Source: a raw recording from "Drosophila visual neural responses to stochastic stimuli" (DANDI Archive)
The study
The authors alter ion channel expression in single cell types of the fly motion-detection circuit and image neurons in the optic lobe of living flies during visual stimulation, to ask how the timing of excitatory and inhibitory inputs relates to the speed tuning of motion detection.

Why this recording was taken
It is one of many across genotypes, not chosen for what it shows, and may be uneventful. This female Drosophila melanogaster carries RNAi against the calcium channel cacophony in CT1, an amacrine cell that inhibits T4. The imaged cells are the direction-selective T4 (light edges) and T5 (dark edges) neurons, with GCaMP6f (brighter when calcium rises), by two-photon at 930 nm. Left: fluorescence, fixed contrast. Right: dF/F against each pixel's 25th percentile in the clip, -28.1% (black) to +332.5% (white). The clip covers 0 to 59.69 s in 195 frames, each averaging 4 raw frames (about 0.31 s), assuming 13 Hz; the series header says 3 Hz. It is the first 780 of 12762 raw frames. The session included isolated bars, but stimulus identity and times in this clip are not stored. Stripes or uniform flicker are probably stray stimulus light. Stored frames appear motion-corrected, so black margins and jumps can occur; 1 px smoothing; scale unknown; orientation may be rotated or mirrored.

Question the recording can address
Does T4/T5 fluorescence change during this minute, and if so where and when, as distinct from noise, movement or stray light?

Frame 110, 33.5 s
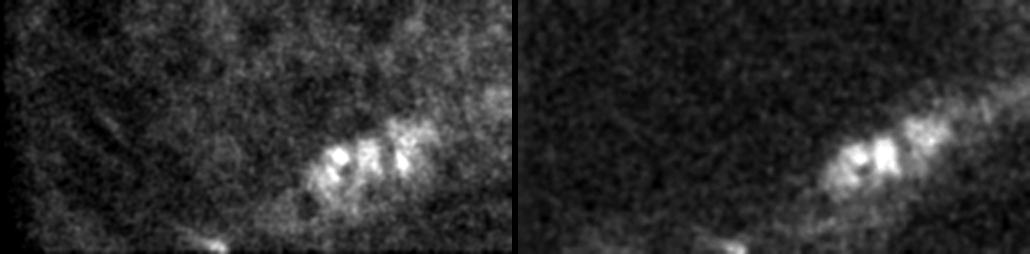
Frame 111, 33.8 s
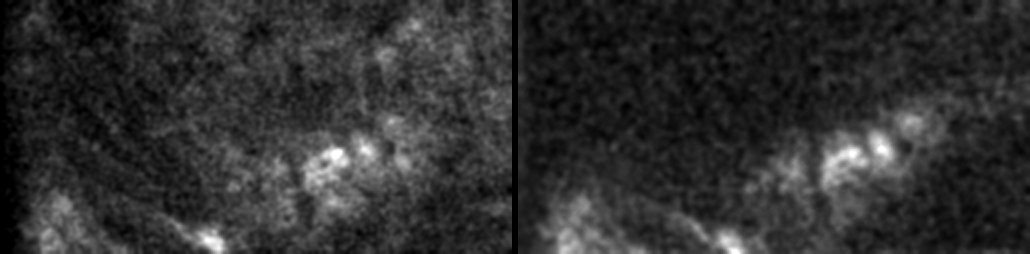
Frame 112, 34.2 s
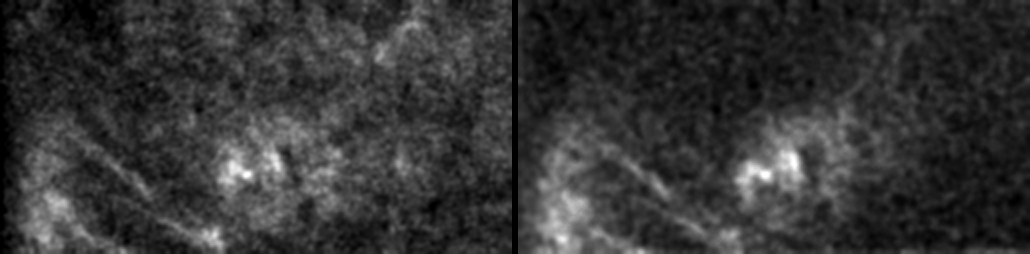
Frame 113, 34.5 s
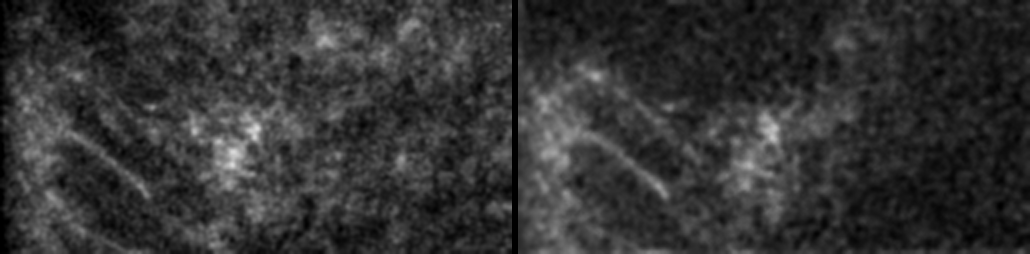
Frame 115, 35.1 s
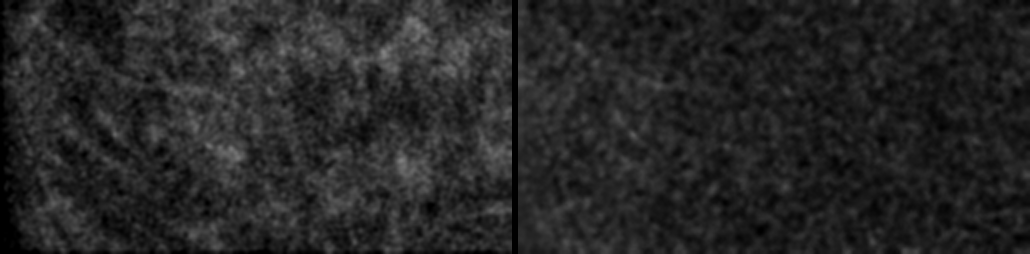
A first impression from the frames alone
At the end of the strong inward front, activity leaves the strip and arcs across the neuropil into tissue that was flat in every other sampled response. Seen: at 34.2 s a weak halo surrounds the last knobbly terminals. At 34.5 s dF/F shows a continuous curved haze running from the granular cluster across the neuropil, away from the strip's axis, with a matching brighter patch in raw fluorescence. The notes treat activity as confined to one strip. Fainter off-strip haze also accompanies the strong outward front at 12.3 and 12.9 s. Established: T4/T5 terminals are sorted into lobula plate layers by preferred direction, so one direction should drive mainly one layer. Inference: the haze could be weak responses in other layers (non-preferred or orthogonal direction), a strip that curves through the plane here, or out-of-focus calcium. If it is a second layer, it is the kind of leak expected when null-side inhibition is weakened, but one fly cannot show that.

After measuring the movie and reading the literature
A faint second wave shadows the bright one
When a bright wave of calcium crosses the fly's motion-sensing nerve endings, a weaker wave crosses nearby tissue at the same time and in the same direction, in both strong passes of the minute; a second layer mapping the same visual space is the simplest reading, but layer identity and cause were not tested.

Untested first: this clip carries no stimulus times, no bar direction, no depth and no z-stack, so which layers are seen, and whether CT1 RNAi matters, cannot be decided from it. The source paper could not be opened.

What is seen comes from one fly and two strong calcium passes, at frames 39-48 and 107-114, which travel in opposite directions. The first reader noticed a haze leaving the bright strip at frames 112-113. It is real in raw fluorescence: +52%, 8.7 quiet SD at frame 113, with controls flat and shifts of at most a pixel. But it is not late or unique. Counting only pixels at least 14 px from the strip, a band exceeds the highest of 136 quiet frames in 9 frames spread over both passes, and its peak moves with each pass. It stays 48-68 px to the same side of the front in 6 of 6 paired frames not cut by the image edge. Since that side does not change when travel reverses, it marks a place in the tissue, not a delay.

The 'strip' itself uses two adjacent footprints, one per pass, uncorrelated with each other; the weak event at 79-84 matches the first. Opposite-preferring layers are known to lie side by side (PMC5582866) and several layers cover the same visual space (PMC8769539). The simplest inference is that the companion is another layer responding weakly, at about 60%.

Against this: haze lies on both sides of the strip and is brighter below at four frames; blurring accounts for 27-48% at frames 43 and 110, though 1% at 41, 112 and 113; the first pass includes a field-wide rise; the weak event shows no ordered companion. A layer bending through the plane (20%) and out-of-focus light (15%) remain.

Across movies, a second zone travelling with the first is clear in 1 of 5, a fly of the same genotype, where both are bright. None of 3 controls shows a travelling companion, although two have zones that rise together in one pass. I therefore withdraw the claim that controls argue against a CT1 leak: it is untested either way.

Nearest opened work is PMC8769539. What is left as new is only this image of a faint companion band, which that work would lead one to expect. Four-frame averaging and smoothing could blur the band but not create a separate moving peak. The finding is real, corrected in extent, and ordinary. Averaging known stimulus repeats at matched planes would decide it.

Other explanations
1) The same layer curving through the plane (20%). For: one continuous-looking arc at frame 113; the companion shows no consistent sublayer shift between sweeps (mean 5.5 px, sign mixed). Against: dip between strip and companion at frame 113. Needs a z-stack.
2) Out-of-focus light from active terminals or fibres (15%). For: diffuse, weak, two-sided haze; blur R2 0.48 at 110. Against: a local remote peak 14.5 SD at 113, blur R2 0.01 at 41, 112 and 113, and sweep 2/1 ratio 3.8 at x155-180 while the strip is 0.98-1.32. The blur model had three Gaussian widths and in-plane sources only, so out-of-plane sources are untested.
3) Movement, stray light or processing (under 5%). Against: shifts at most 1 px and local moving shape. For a small part: field-wide rise in sweep 1.
Separate question, not an exclusive rival: is the weak band caused by CT1 RNAi? Cannot tell. No matched-plane control; 0 of 3 controls showed a travelling companion, which neither supports nor excludes it.

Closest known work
Nearest, PMC8769539 (opened, passages): T4/T5 terminals lie in four layers whose subtypes cover overlapping visual space, with tuning in layers A/B spread to diagonals and the mix depending on dorsoventral plane. Same: several layers map the same space and are not strictly cardinal. Differs: known moving edges, sorted ROIs, wild type. Left as new: only the picture of a faint band accompanying the main wave in one CT1 RNAi fly, which that organisation would predict. PMC5582866 (opened, passages): layers 1-4 with opposite pairs adjacent, direction selectivity about 0.8 in each; differs in having known directions and no travelling companion. PMC5047565 (opened, passages): cardinal gratings activate specific sublayers, diagonals have separate regions. PMC13211874 (opened, passages): blocking C2 raises null-direction response, CT1 named as parallel suppression; other cells. PMC8371135 (abstract only): CT1 as input to T5.

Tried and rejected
Event unique to 112-113: rejected. Delay behind the strip: rejected by constant offset sign. Movement: at most 1 px. Simple in-plane blur: rejected at 41, 112 and 113, only partly at 43 and 110. Mirror control below the strip: came out against specificity, that side is also bright; it contains the other footprint of the strip and fibres, so it is not a clean control. Moving-path score 14-38 against 9.2 in 121 quiet windows: kept as secondary, since light from the strip at the right edge could enter that band; replaced by the remote-only test. Automatic region count and first ROI z-scores in other movies: not used because slow activity inflates the MAD. My earlier statement that controls argue against a CT1 leak: withdrawn. Excerpting and averaging: 4 raw frames per image can smear along the travel direction but would not create a separate remote peak; tests used raw fluorescence, not the dF/F panel; the decoded picture is 8-bit, smoothed and motion-corrected upstream; quiet frames were chosen around the visible events; one minute of 12762 raw frames cannot show how often this recurs.

